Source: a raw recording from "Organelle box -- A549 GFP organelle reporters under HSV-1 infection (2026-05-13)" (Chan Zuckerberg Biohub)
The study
Live human lung adenocarcinoma cells (A549), each well carrying one GFP-tagged organelle marker, were left uninfected or infected with mCherry-tagged herpes simplex virus 1 (HSV-1) at MOI 3 and filmed on a spinning-disk confocal. The collection pairs organelle reporters with label-free phase, DNA and virus signals; with this marker there are 15 infected fields (well C3) and 9 uninfected fields (well D3).

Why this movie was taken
It is one uninfected control field from well D3, for comparison with infected fields; no virus was added. Top left: GFP-tagged COG8, a Golgi apparatus marker (maximum projection, which may not span the cells' whole depth). Top right: label-free phase, one plane. Bottom left: the channel for the virus's mCherry, one plane. Bottom right: Hoechst (DNA), one plane. There are 8 frames, 3 h apart, at 0 to 21 h after virus was added to the infected wells; 0.352 µm per pixel. Cells can move, divide or detach unseen between frames. Contrast is fixed, with gamma 0.7, and the brightest parts can saturate; bleaching, drift and focus are uncorrected. Fields of one well may overlap and are not independent replicates. The field was not chosen for what it shows.

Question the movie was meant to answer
Without virus, what do the COG8-GFP signal, the nuclei, the cell layer and the mCherry channel look like over 21 h, and does any of them change?

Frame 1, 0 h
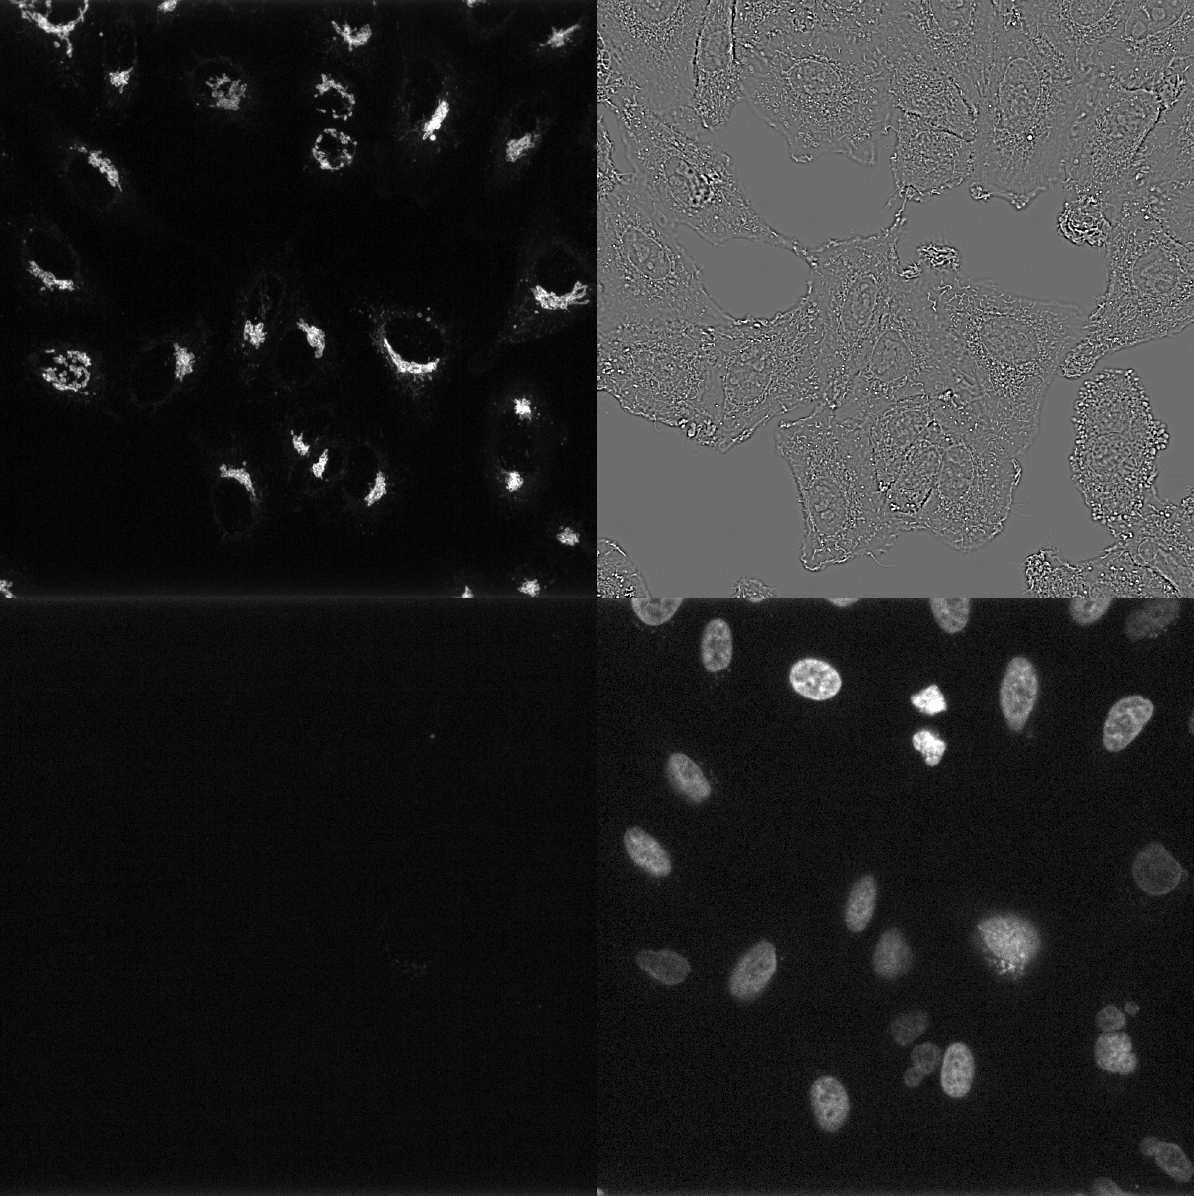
These A549 cells form a flat, subconfluent epithelial sheet. In each, COG8-GFP reports the Golgi through a subunit of the COG complex, which tethers vesicles recycling enzymes between cisternae and so sustains glycosylation. In other mammalian cells, dynein and microtubules gather the stacks into a ribbon beside the centrosome; mitosis breaks the ribbon up and daughter cells rebuild it. HSV-1 is known to disperse the Golgi (PMC5572415), so this virus-free field tests how much the Golgi, nuclei and layer change unaided.

At 0 h most cells look like interphase cells, with oval nuclei and a compact COG8 ribbon or crescent against one side. Two adjacent cells have small, bright, compact nuclei, each ringed by COG8 fragments, and a phase boundary between them: probably sisters just out of mitosis, still reassembling their Golgi. A few others have Golgi elements spread over the nucleus, so an open Golgi is not by itself a sign of infection.

The population is not uniform: some nuclei are lobed or accompanied by small bodies, suggesting earlier segregation errors. One granular, poorly spread cell at right holds clustered nuclei between two COG8 patches at opposite ends; it may be stressed or freshly out of a division. The mCherry channel is nearly dark: its clearest speck coincides with a phase granule and a round COG8-channel spot, and fainter ones lie in a cell with Hoechst puncta, so autofluorescence or bleed-through is likely.

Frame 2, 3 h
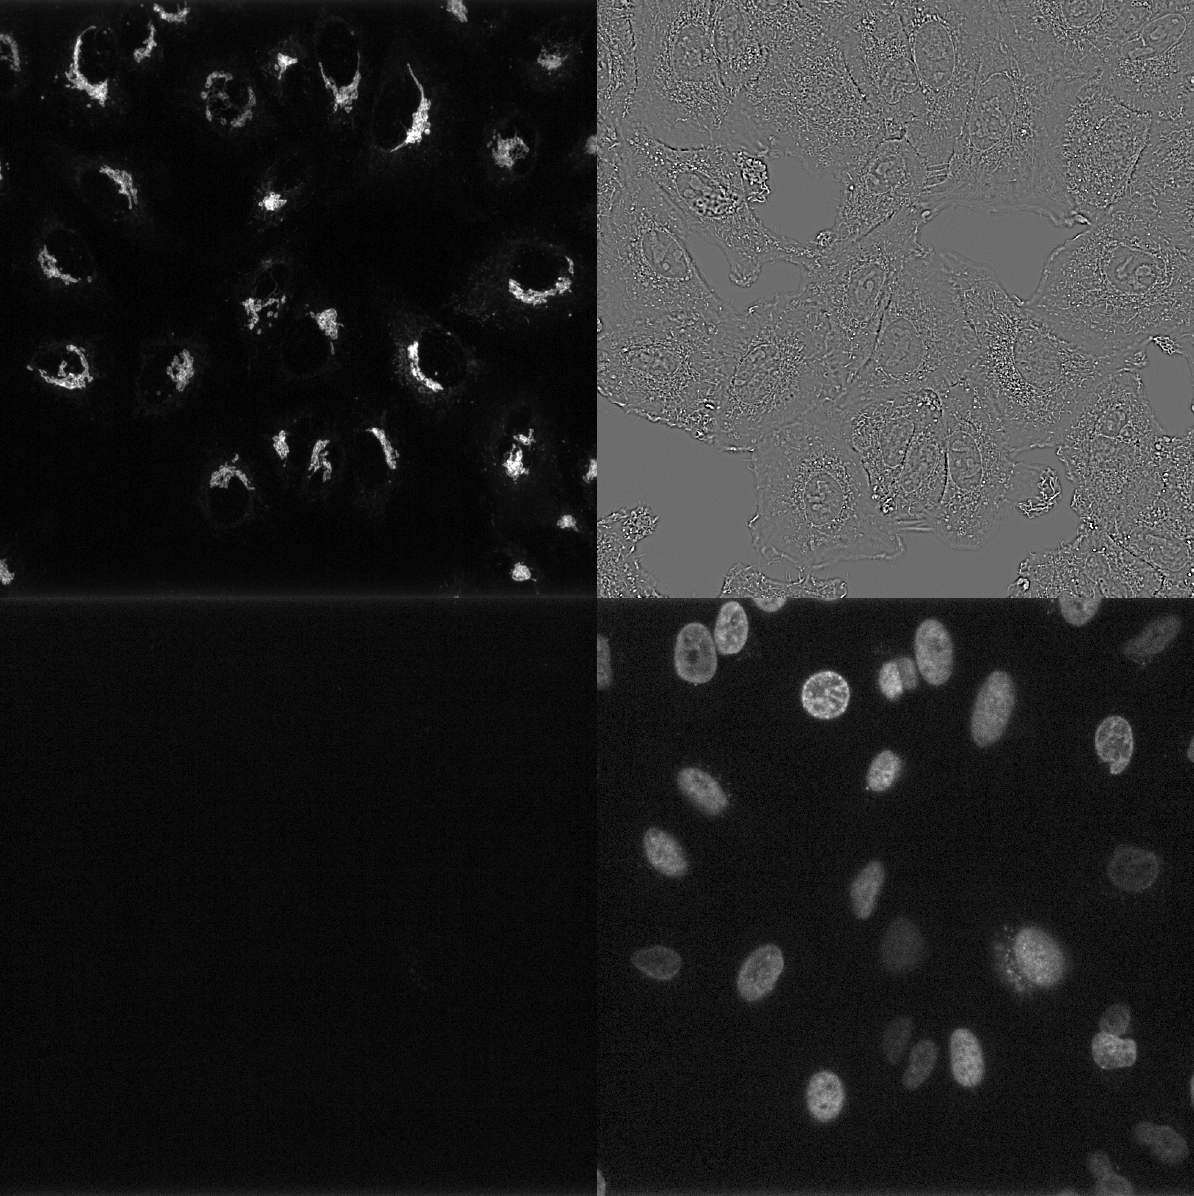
The probable sisters at the upper centre have moved into early interphase, supporting the earlier reading. Their condensed nuclei are replaced by two larger, dimmer ones farther apart, as chromatin decondenses, and each cell's COG8 fragments have gathered into one compact cluster. One daughter nucleus looks split, by a lobe or an overlapping neighbour. At left, a cell whose Golgi spread over its nucleus now holds it mostly as a perinuclear crescent, so open forms can regather without virus.

Their upper-left neighbour is different: its nucleus has rounded with clumped, thread-like chromatin and COG8 pieces ring it. It may be in late G2 or prophase, though the cell is still flat.

The layer is spreading, and lamellae narrow the central gaps. The granular cell at right, with its clustered nuclei, has flattened, and its two Golgi patches now lie close together, which fits recovery after a division better than injury. The mCherry channel remains nearly dark, with only faint specks beside the same cell's Hoechst puncta as at 0 h, consistent with autofluorescence.

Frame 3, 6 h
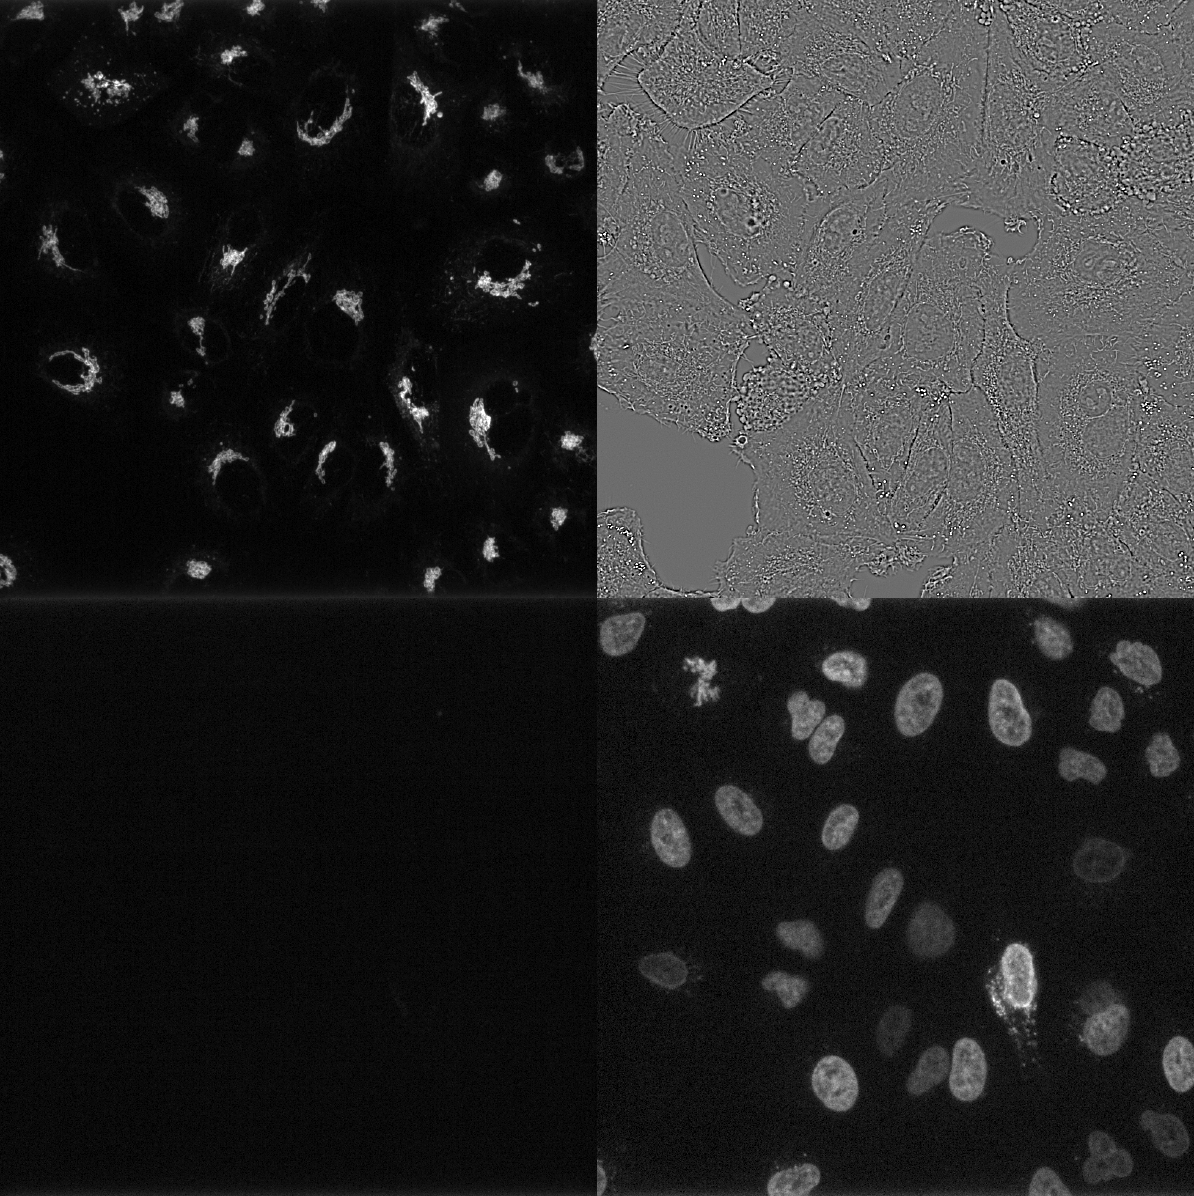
Without virus, the sheet is proliferating and cycling its Golgi. The cell I suspected of late G2 or prophase has probably divided: two nuclei lie side by side near its former place, each with a small compact COG8 cluster. Single nuclei at lower left and upper right also appear replaced by pairs with irregular outlines and one small COG8 cluster each, as expected soon after mitosis. Linking them as sisters is an inference across a 3 h gap.

Toward the upper left, a cell has probably entered prometaphase: its chromosomes are condensed and not aligned on a plate, and its COG8 ribbon has broken into a central patch with scattered fragments, so Golgi dispersal here needs no infection.

The cell with Hoechst puncta has narrowed between neighbours, and its nucleus and puncta have brightened, perhaps from stress and lysosomal dye uptake, though focus could contribute. Spreading and division have nearly closed the central gaps. The mCherry channel shows only faint specks.

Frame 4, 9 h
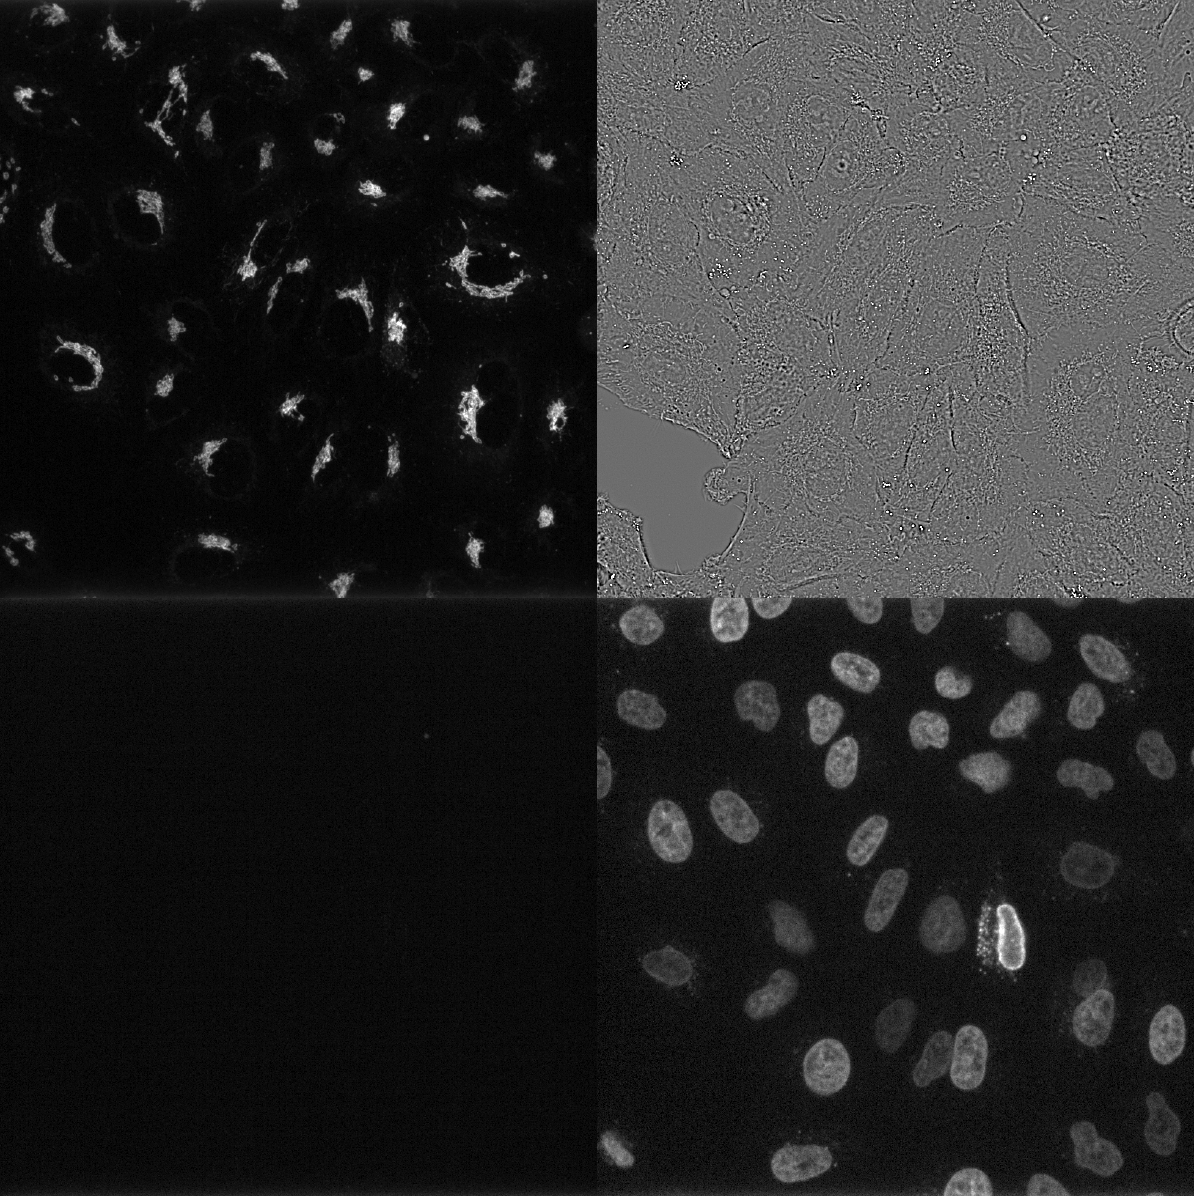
Cells kept dividing through this interval and rebuilt their Golgi each time. The prometaphase cell has probably completed mitosis: two interphase nuclei flank its former place, each beside gathered COG8 signal, one already an elongated ribbon. Near the upper centre, two large oval nuclei, each with a long COG8 ribbon at 6 h, appear replaced by four smaller, indented nuclei with small clusters, suggesting two unseen divisions. Mitosis usually takes about an hour, so a 3 h gap can hide it. At the right edge, a cell cut by the field has rounded up, and where a dense COG8 patch stood at 6 h only a faint haze with two dots remains, so it is probably in mitosis too. Most of the daughters that were rounded and granular at 6 h have respread, though one at upper right is still granular and some nuclei stay indented.

The stressed cell differs: its Golgi has drawn into a compact patch while its nucleus has narrowed, with a brighter Hoechst rim. Chromatin compaction is possible, but death is not established.

The central gaps have closed, leaving a shrinking one at lower left. The mCherry channel stays dark; its one clear speck coincides with a round COG8-channel spot and a phase granule, consistent with autofluorescent debris.

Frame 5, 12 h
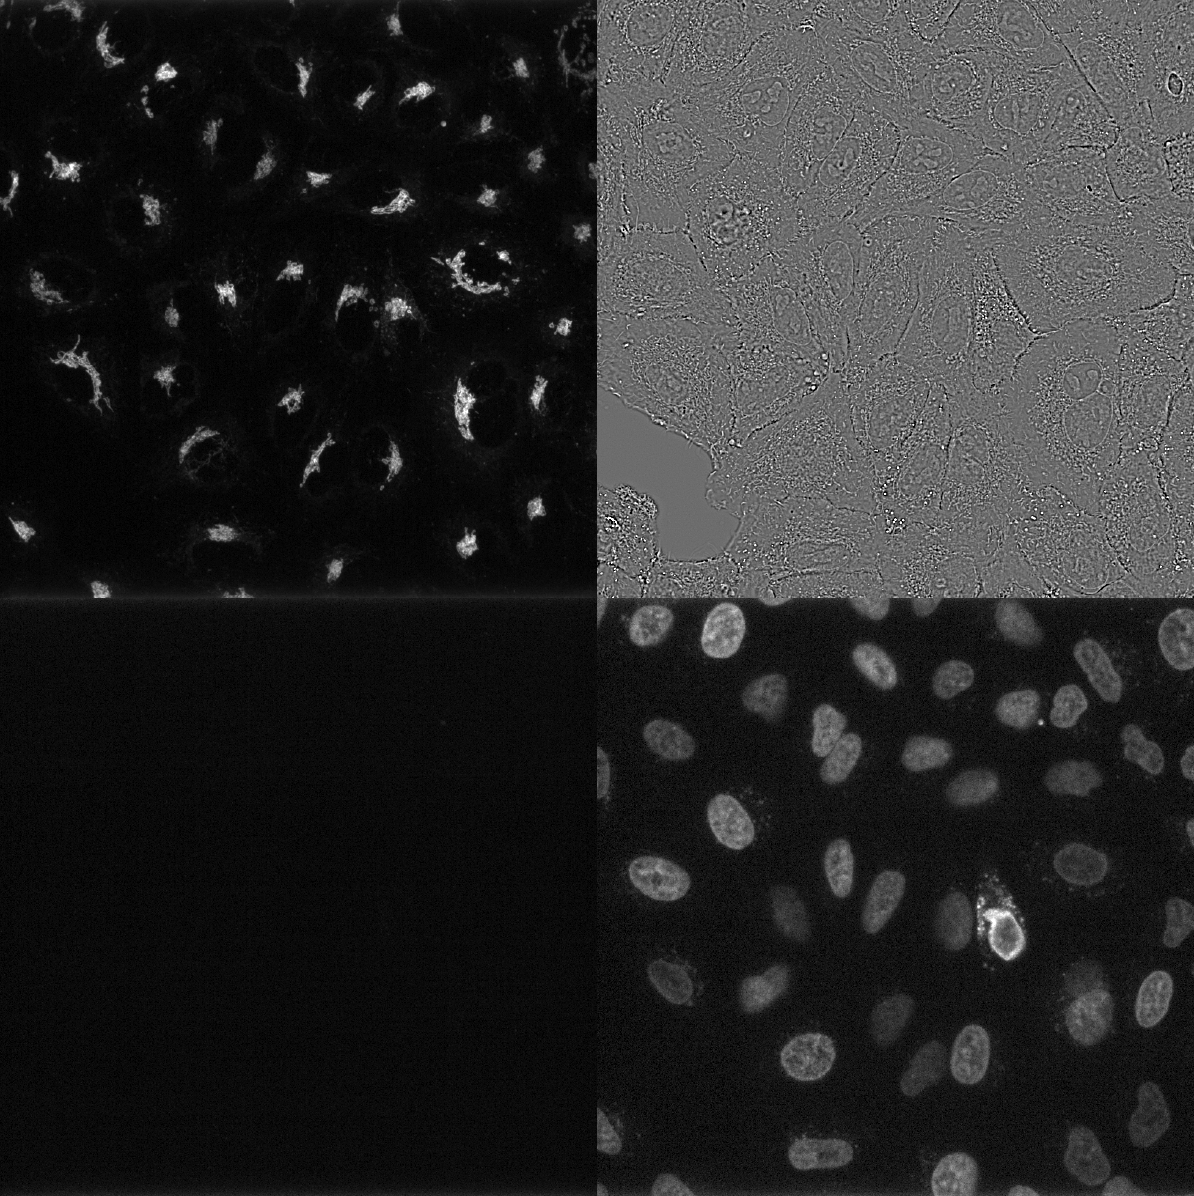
With no mitotic figure in view, the cells are mostly in interphase, and their Golgi are being remodelled rather than dismantled. The four probable daughters near the upper centre now have smoother oval nuclei, and one has stretched its small COG8 cluster into a ribbon, as expected when chromatin decondenses and cisternae relink. At the right edge, where a rounded cell had lost its Golgi signal at 9 h, a flat cell now holds a compact COG8 cluster beside its nucleus, probably a daughter. Toward the upper left, a strung-out ribbon has gathered into a cluster with a few fragments, while a large cell at left has extended a branched one, so Golgi shape varies within uninfected interphase.

The stressed cell stays attached. Its nucleus is shorter and rounder, with a bright, folded Hoechst rim and cytoplasmic signal spreading around it, and its COG8 patch has loosened. The earlier narrowing was therefore not steady compaction; dye uptake or early injury remains possible.

Cells bordering the remaining gap still creep inward. The lone mCherry speck, now fainter, moved with matching COG8-channel and Hoechst spots, favouring autofluorescent debris over viral expression.

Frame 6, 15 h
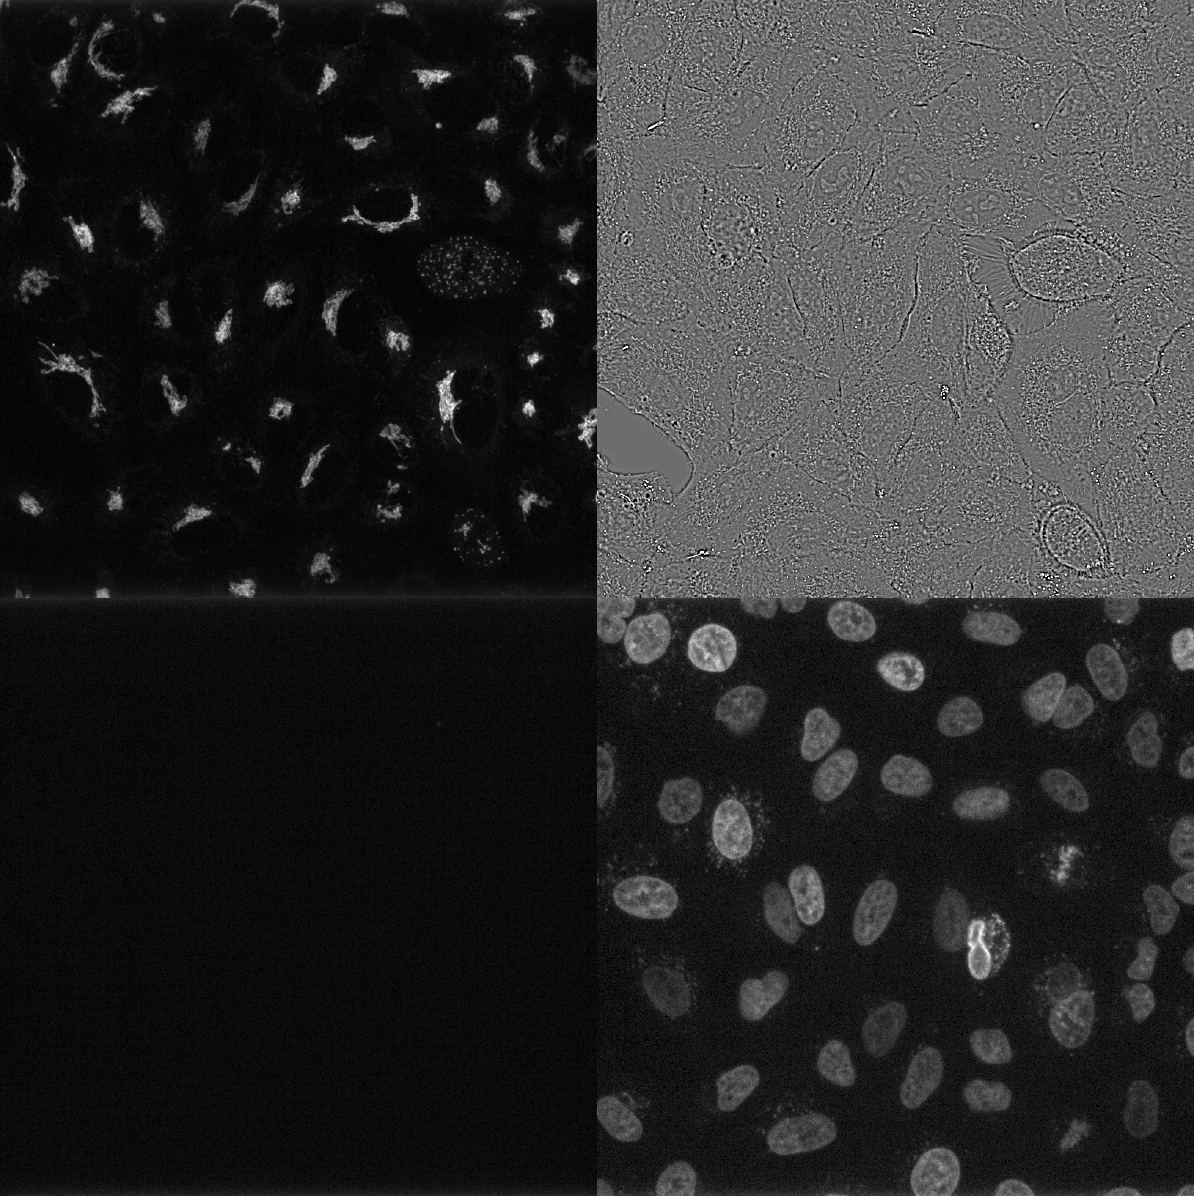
Two uninfected cells at right are now in mitosis, and each has dismantled its Golgi. The larger, which held an open COG8 ring at 12 h, has rounded up on retraction fibres, with condensed chromosomes in an irregular band (late prometaphase or early metaphase) and COG8 in many separate dots. In another human cell line the Golgi extends to encircle the nucleus in G2 (PMC7290758), so that ring was probably its premitotic form. In other mammalian cells, CDK1 and Plk1 phosphorylate the Golgi protein GRASP65, unlinking the ribbon (PMC4726779). The smaller cell, at lower right, has a plate-like chromosome bar and coarser fragments. This dispersal is more even than in the interphase neighbours, and chromosome condensation explains it.

Another cell may follow: at upper left a bright nucleus has rounded, with coarsely clumped chromatin and a long COG8 crescent, suggesting late G2 or prophase. Three single nuclei along the lower and right sides appear replaced by pairs with small or broken COG8 clusters, probably unseen divisions.

Rounding exposes bare substrate beside the larger mitotic cell, while spreading shrinks the lower-left gap. The stressed cell's nucleus has pinched into two bright-rimmed lobes, yet its COG8 patch persists; death remains unproven. The mCherry channel still shows only the faint speck matching a COG8-channel spot.

